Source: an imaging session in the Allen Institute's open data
# Deep visual cortex in a running mouse: cells that vary with the eye, and cells that prefer a blank screen

This mouse ran almost all the time, and when it set off after a pause its eye usually jumped sideways. Deep in its primary visual cortex, such small movements left a clear mark. Eye position predicted the size of a cell's response to a picture better than running speed or pupil size. It made some pairs of cells fluctuate together and others in opposition, and in a few cells it changed which picture was the favourite.

Two other things stand out. When a picture was repeated, the fluorescence of well-driven cells weakened much less than that of the tissue around them, and it rose sooner. And when the screen was blank, most of the detectable activity came from just 15 cells. These were active between pictures, and several kept climbing when a picture failed to appear.

## The circuit and the experiment

Primary visual cortex receives the retinal image by way of the thalamus. Each of its excitatory neurons responds to particular patterns of light and dark in a small part of that image, its receptive field. The deep layers combine thalamic input with input from the layers above and send the result to other cortical areas and to the midbrain.

The 199 excitatory cells described here lay 375 micrometres below the surface, a depth the Allen Institute assigns to layer 5, though they may be near its border with layer 4. They contained GCaMP6f, a protein that brightens when firing lets calcium in. Responses are given as percent brightening. The surrounding mesh of axons and dendrites, the neuropil, also glowed with every picture, and its light has been subtracted from the cells.

The mouse, a five-month-old female, stood on a running disc with her head fixed under the microscope. She had been trained to lick for water when a picture changed. On this day the spout was withdrawn and she only watched. The eight natural pictures were nearly new to her, seen in one earlier session. Each appeared for a quarter of a second, followed by half a second of grey, and repeated about twelve times before another replaced it. The hour held 354 changes and 186 omitted flashes. Five minutes of grey came before and after, and a 30-second film was shown ten times at the end. She ran during 93% of the hour, at a median of 24 cm/s, and did most of her pausing in the last twenty minutes.

All measurements come from this one session. Results from other work, and guesses, are marked as such.

## 1. A few cells mark each picture's arrival, and others its removal

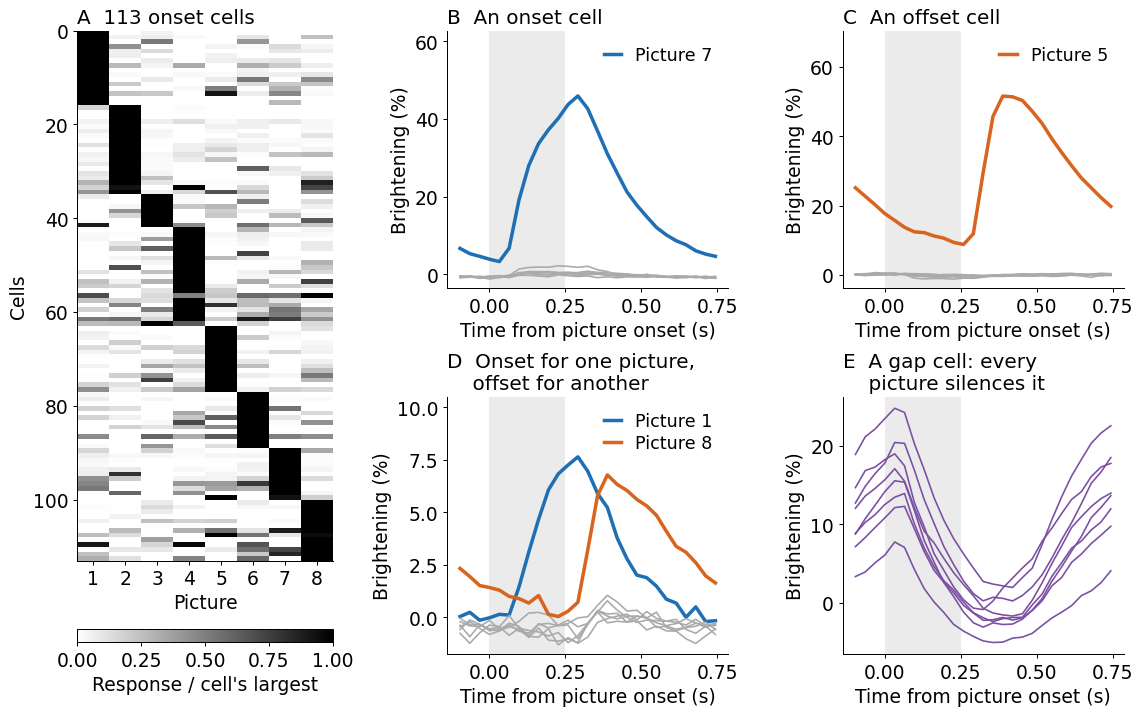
The appearance of at least one picture reliably brightened 113 cells (57%) by 2% or more. Of these onset cells, 70 answered a single picture and 29 answered two (panels A and B; shading marks the picture). Any one picture recruited only 15 to 25 cells. Even the strongest were very selective: in the 38 cells that brightened by over 10%, the second-best picture gave a median of 11% of the best response. Responses reached half height about 120 ms after onset, and the population identified the picture on 98% of held-out flashes. Neighbours shared a favourite little more often than distant cells did.

Twenty-two cells (11%) responded when a picture disappeared, reaching half height about 80 ms after it went. They were selective too, with 15 marking the removal of just one picture (panel C). Fifteen of the 22 were also onset cells, and in 13 of those the best offset came from a picture whose onset did not drive them (panel D). That is about what chance would give if the two preferences were unrelated. No such response came at the moment when an omitted flash would have ended.

The likely reason is that returning to grey is itself a patterned stimulus. Every bright patch darkens and every dark patch brightens, so a receptive field can match the appearance of one picture and the disappearance of another. Rebound from inhibition could also contribute.

Cells that ignored these eight pictures could often be driven by something else. The film drove repeatable responses in 120 cells, including 34 of the 67 that had no clear response during the flashes.

## 2. Eye position changes what a cell sees

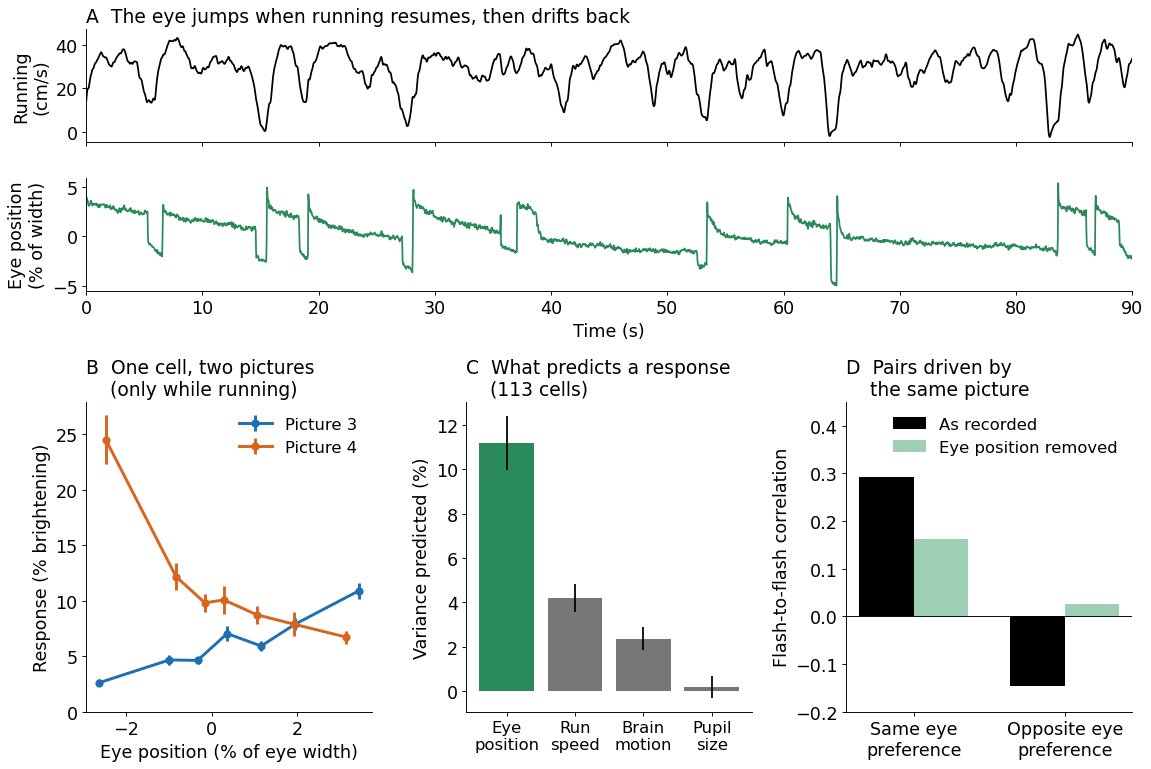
The eye followed the rhythm of running. It tended to move one way as the mouse slowed, jump the other way as she set off, and then drift back (panel A). A jump accompanied 81% of 126 starts from a clear standstill, typically 0.1 s after the wheel began to turn, against 12% expected by chance. The eye's usual horizontal range was about 8% of its width, or very roughly ten degrees. Other work shows that such jumps in head-fixed mice accompany attempted head turns (Current Biology, 2020, PMC7284311).

The response to the favourite picture varied with horizontal eye position in 82 of the 113 onset cells, with 51 preferring one direction and 31 the other. About 65 still showed a clear effect after allowing for running and slow drift. On held-out flashes, eye position predicted on average 11% of the flash-to-flash variance. The median was 6%, but it exceeded 25% in 15 cells and reached 60% in one. Running predicted 4%, movement of the brain 2%, and pupil size almost nothing (panel C). Most of the variance, which includes measurement noise, remained unexplained.

The effect belonged to the combination of cell and picture. Among 24 cells that were sensitive to eye position for at least two pictures, 13 preferred opposite directions for different pictures. As the eye moved across its range, the cell in panel B went from 3% to 11% for one picture and from 25% to 7% for another, so its favourite switched. Several of the other reversals involved weak responses. About half of the 13 remained clear after allowing for running and slow drift, and four held in the raw fluorescence.

The population therefore carried a record of where the eye pointed, but in a different form for each picture. While the mouse ran, responses to a given picture predicted eye position with a correlation of 0.70. The same readout applied to a different picture reached only 0.17.

Arousal, a shift of focus or a simple eye-position gain should push a cell the same way for every picture. Reversals are what one expects if the picture slides across a small receptive field, bringing a useful edge into it or carrying one away. That is the probable mechanism, although receptive fields were not mapped.

## 3. The moving eye creates apparent teams and apparent rivals

Across the whole population, cells fluctuated almost independently from flash to flash. Their mean pairwise correlation was about 0.01, though removing the neuropil's glow may also remove some real shared activity. Pairs driven well by the same picture averaged 0.10, but that average hid two opposite patterns (panel D above). The 67 pairs that clearly preferred the same eye direction correlated at 0.29. The 55 pairs with opposite preferences correlated at −0.15, as though they inhibited each other.

Allowing for eye position brought these values to 0.16 and 0.03. The apparent rivalry vanished, and the apparent cooperation nearly halved. Some coupling survived. The tightest group, three cells tuned to one picture, fell from correlations of 0.74–0.83 to 0.49–0.62. They may share inputs or excite each other, or eye position may have been captured imperfectly.

The eye also distorted the effect of running. With slow drift set aside, faster running seemed to enhance 51 cells and suppress 12. With eye position taken into account, 40 were enhanced and only 2 suppressed. A real boost remained: at similar eye positions, responses were about 35–45% larger during running than during pauses, compared with 65% when the eye was ignored. Such a boost is well known from other work (eLife, 2016, PMC5030095). Here, running seems to have acted by two routes. It raised responses broadly, probably through modulatory inputs, and it came with shifts of the eye, which helped some cells and hindered others.

## 4. Repetition dims the surroundings more than the cells, and strong responses rise sooner

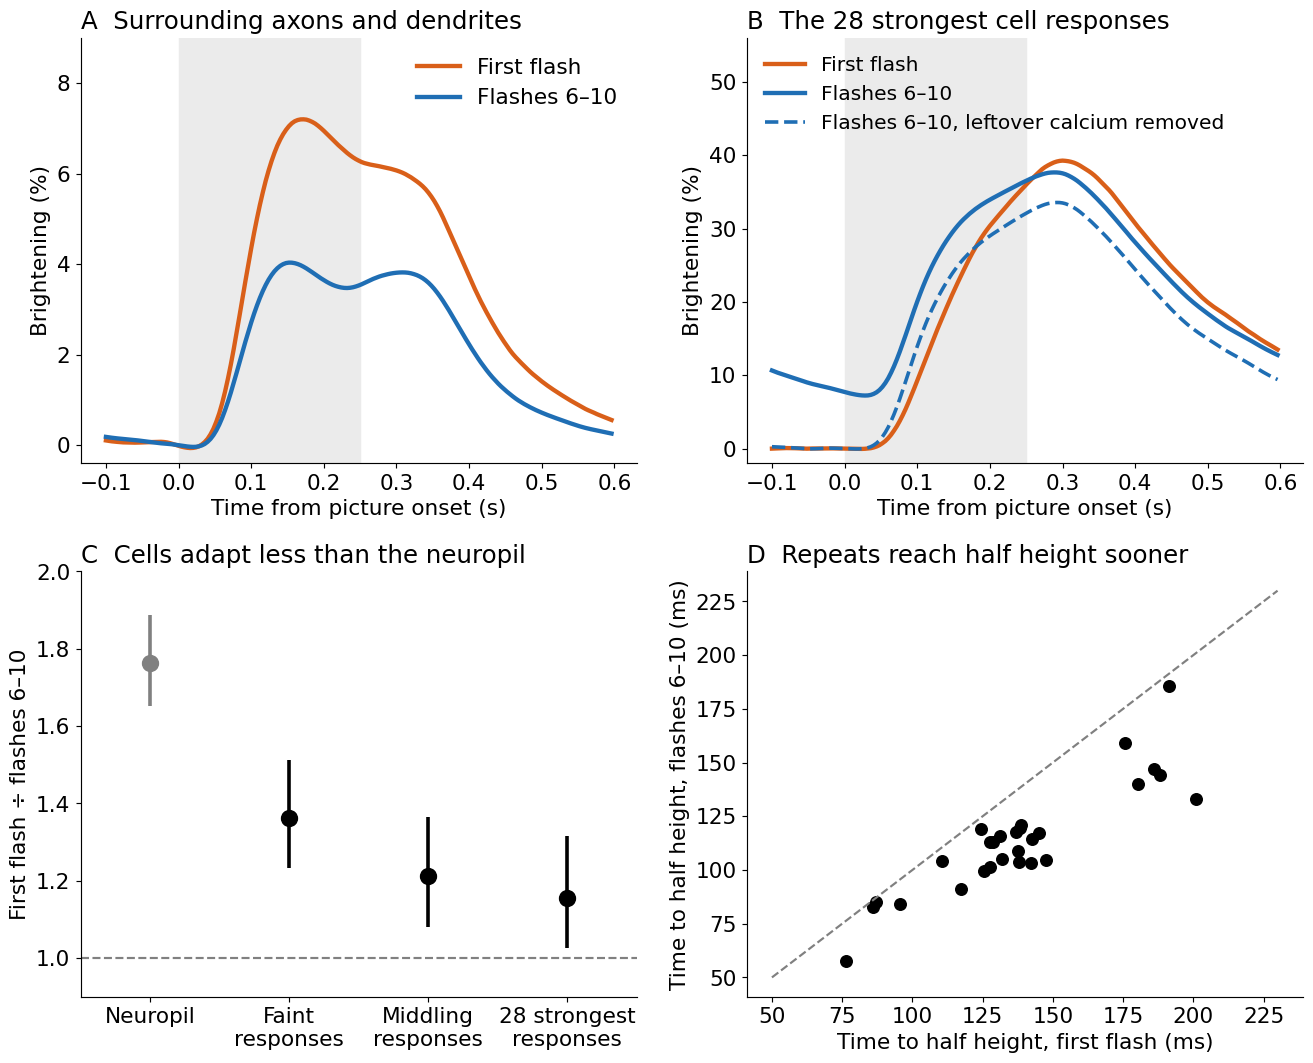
The neuropil adapted in the textbook way. Its response to the first flash of a picture was about 1.7 times its response to flashes six to ten, and the drop occurred for all eight pictures (panel A).

The cells weakened less. For the 28 largest responses, from 27 cells, the first flash was only 1.17 times the later ones, or 1.24 without any neuropil subtraction. Repeats reached almost the same peak, but they started about 7 percentage points higher because calcium was left over from the preceding flash (panel B). With that removed, the average brightening during the picture was the same on first and later flashes, while the first peak was about 1.2 times as high. Repeats were stronger early in the flash and weaker late.

Middling responses were spared almost as well, with a ratio of 1.2. Faint ones, of 2–5%, adapted more, with a ratio near 1.4, although that figure depends on how the neuropil is removed (panel C; bars are 95% intervals). Among all onset cells, 21 weakened significantly and 12 grew. One measure disagrees: automatically detected calcium events were 1.8 times larger on the first flash even for the strong responses. The sparing is thus clear in fluorescence and uncertain in spikes.

All 28 strong responses also reached half height sooner on repeats (panel D), the median falling from 139 to 113 ms. The advance was 17 ms without neuropil subtraction, and only 6 ms in the neuropil itself. About half of it reflects the lower peak, since repeats crossed a fixed level of brightening only 12 ms sooner. Leftover calcium, which can make the indicator respond faster, may also contribute. A skipped flash, which gave extra time for calcium to clear, cost only 5 ms, but the advance shrank to about 10 ms when a cell had failed to answer the preceding flash.

If the firing itself comes earlier, one guess covers both observations. A new picture may bring a broad wave of input that also recruits strong inhibition, delaying even the best-matched cells. With repetition, synapses depress and excitation and inhibition shrink together. Marginal responses fade, while well-matched cells get through earlier. Inhibition was not recorded, and adaptation in the retina could contribute.

A slower decline ran through the hour. At similar running speeds and eye positions, the median onset response was 17% smaller in the last twenty minutes than in the first. Growing familiarity could explain this, but so could slow changes in arousal or focus, since the pupil widened and resting fluorescence fell by 5%.

## 5. Fifteen cells supply most of the activity on a blank screen

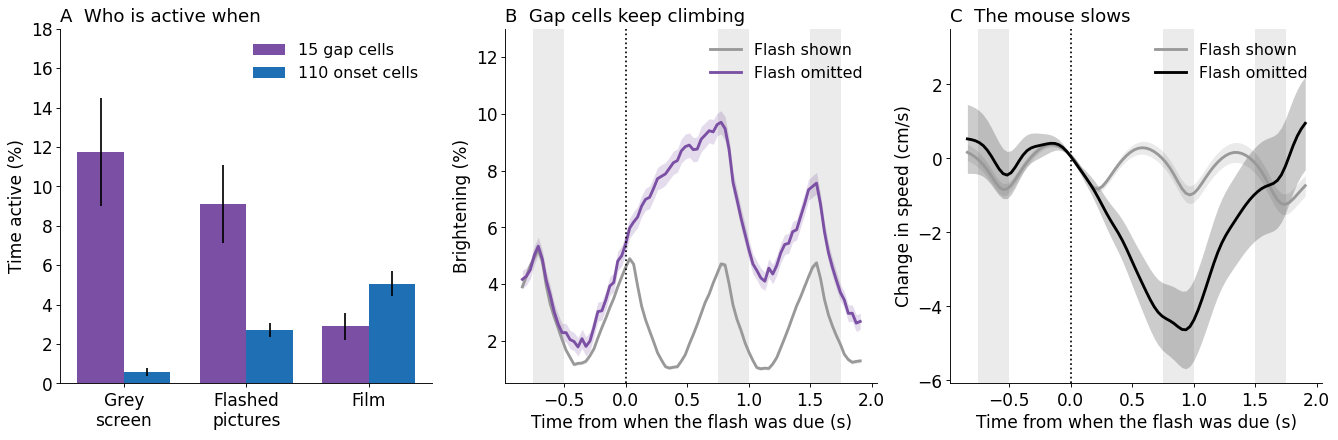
Fifteen cells (8%) brightened late in the grey gap between pictures and typically dimmed when the next one arrived. Panel E of the first figure shows one. The rise was present without neuropil subtraction in 14 of them, and three were also onset cells.

These gap cells, picked out during the flashes, proved to dominate the long grey periods as well. There they were clearly active 12% of the time, against 0.6% for the other 110 onset cells (panel A above). They supplied 63% of all the time that cells spent active, or half of all detected calcium events. Their shares were uneven: two supplied over a quarter of the total, while four were nearly silent. The film reversed the order. Gap cells fell to 3% while onset cells rose to 5%, and 13 of the 15 were quieter than in the preceding grey. Detectable spontaneous activity in this patch was therefore largely the work of different cells from those that answered the pictures.

Gap cells were not indifferent to what had just been shown. Seven rose after nearly every picture, but five rose clearly after only one. In 14, the rise depended on the picture even after allowing for running, pupil size and eye position. About a second after a picture had ended, ten gap cells with no onset or offset response still identified it on 28% of trials, where chance is 12.5%. Their further rise over that interval said little about it, so lingering calcium could explain this without any actively held memory.

Electrical recordings in the same task have found similar stimulus-suppressed neurons, although as a group those did not distinguish between pictures. They are more common in deep layers, fire more at rest, and receive fewer detectable local excitatory connections than stimulus-driven cells, but comparable inhibition (Science Advances, 2025, PMC12094227). A plausible mechanism is a steady drive that is interrupted whenever a picture recruits local inhibition. Different pictures would then leave different depths of suppression to recover from.

## 6. An omitted picture lets a climb continue

When a flash was omitted, the gap cells' mean signal went on rising. It went from 2% at its trough to 5.5% when the flash was due, and reached nearly 10% before the next picture cut it off (panel B above). Five of the 15 cells clearly kept climbing, and three of them supplied two-thirds of the further rise. Most of the others levelled off.

The climb could be mistaken for a signal of surprise, but the timing argues against that. It began before the cells could have known anything was missing, and it slowed afterwards, from 11 to 7 percentage points per second, as accumulating calcium would even under steady firing. Onset cells did not respond in place of their missing picture. Recovery from suppression is enough to explain the pattern, and it agrees with the uninterrupted ramps in the electrical study.

The mouse's running had a similar shape (panel C). With no reward available, she still slowed slightly as each flash approached and sped up after it. When the flash was omitted she kept slowing, losing 4.3 ± 0.9 cm/s, compared with 0.3 across an ordinary flash. Mice in the electrical study also slowed at omissions. A change of picture, the event she had been trained to report, produced no clear slowing over the same interval (1.1 ± 0.7 cm/s). The rhythm may be a habit left from the task. It did not cause the neural climb, which was about as large on the 66 omissions when she did not slow.

## 7. Some gap cells follow slowing and stopping

Across 457 stops, most of them brief, eleven cells changed their activity clearly in the following second. Seven were gap cells, of which five dimmed and two brightened. They did so on the blank screen too, where there was no picture for the eye to shift. Cells that look alike in their response to pictures can thus carry opposite messages about movement. Their prominence may partly reflect the fact that a cell must already be active to show a fall.

Four cells, three of them gap cells, were already dimming in the last 0.4 s before a stop. But the mouse typically began to slow 0.8 s before stopping, so they may simply have followed her speed. Four cells brightened just before a start, but three of those also brightened after stops. Since pauses were brief, they were probably reporting the pause and not preparing the next run. Nothing here clearly foretold an action. Movement probably reached these cells as it happened, through changes in brain state and, when a picture was present, through the eye.

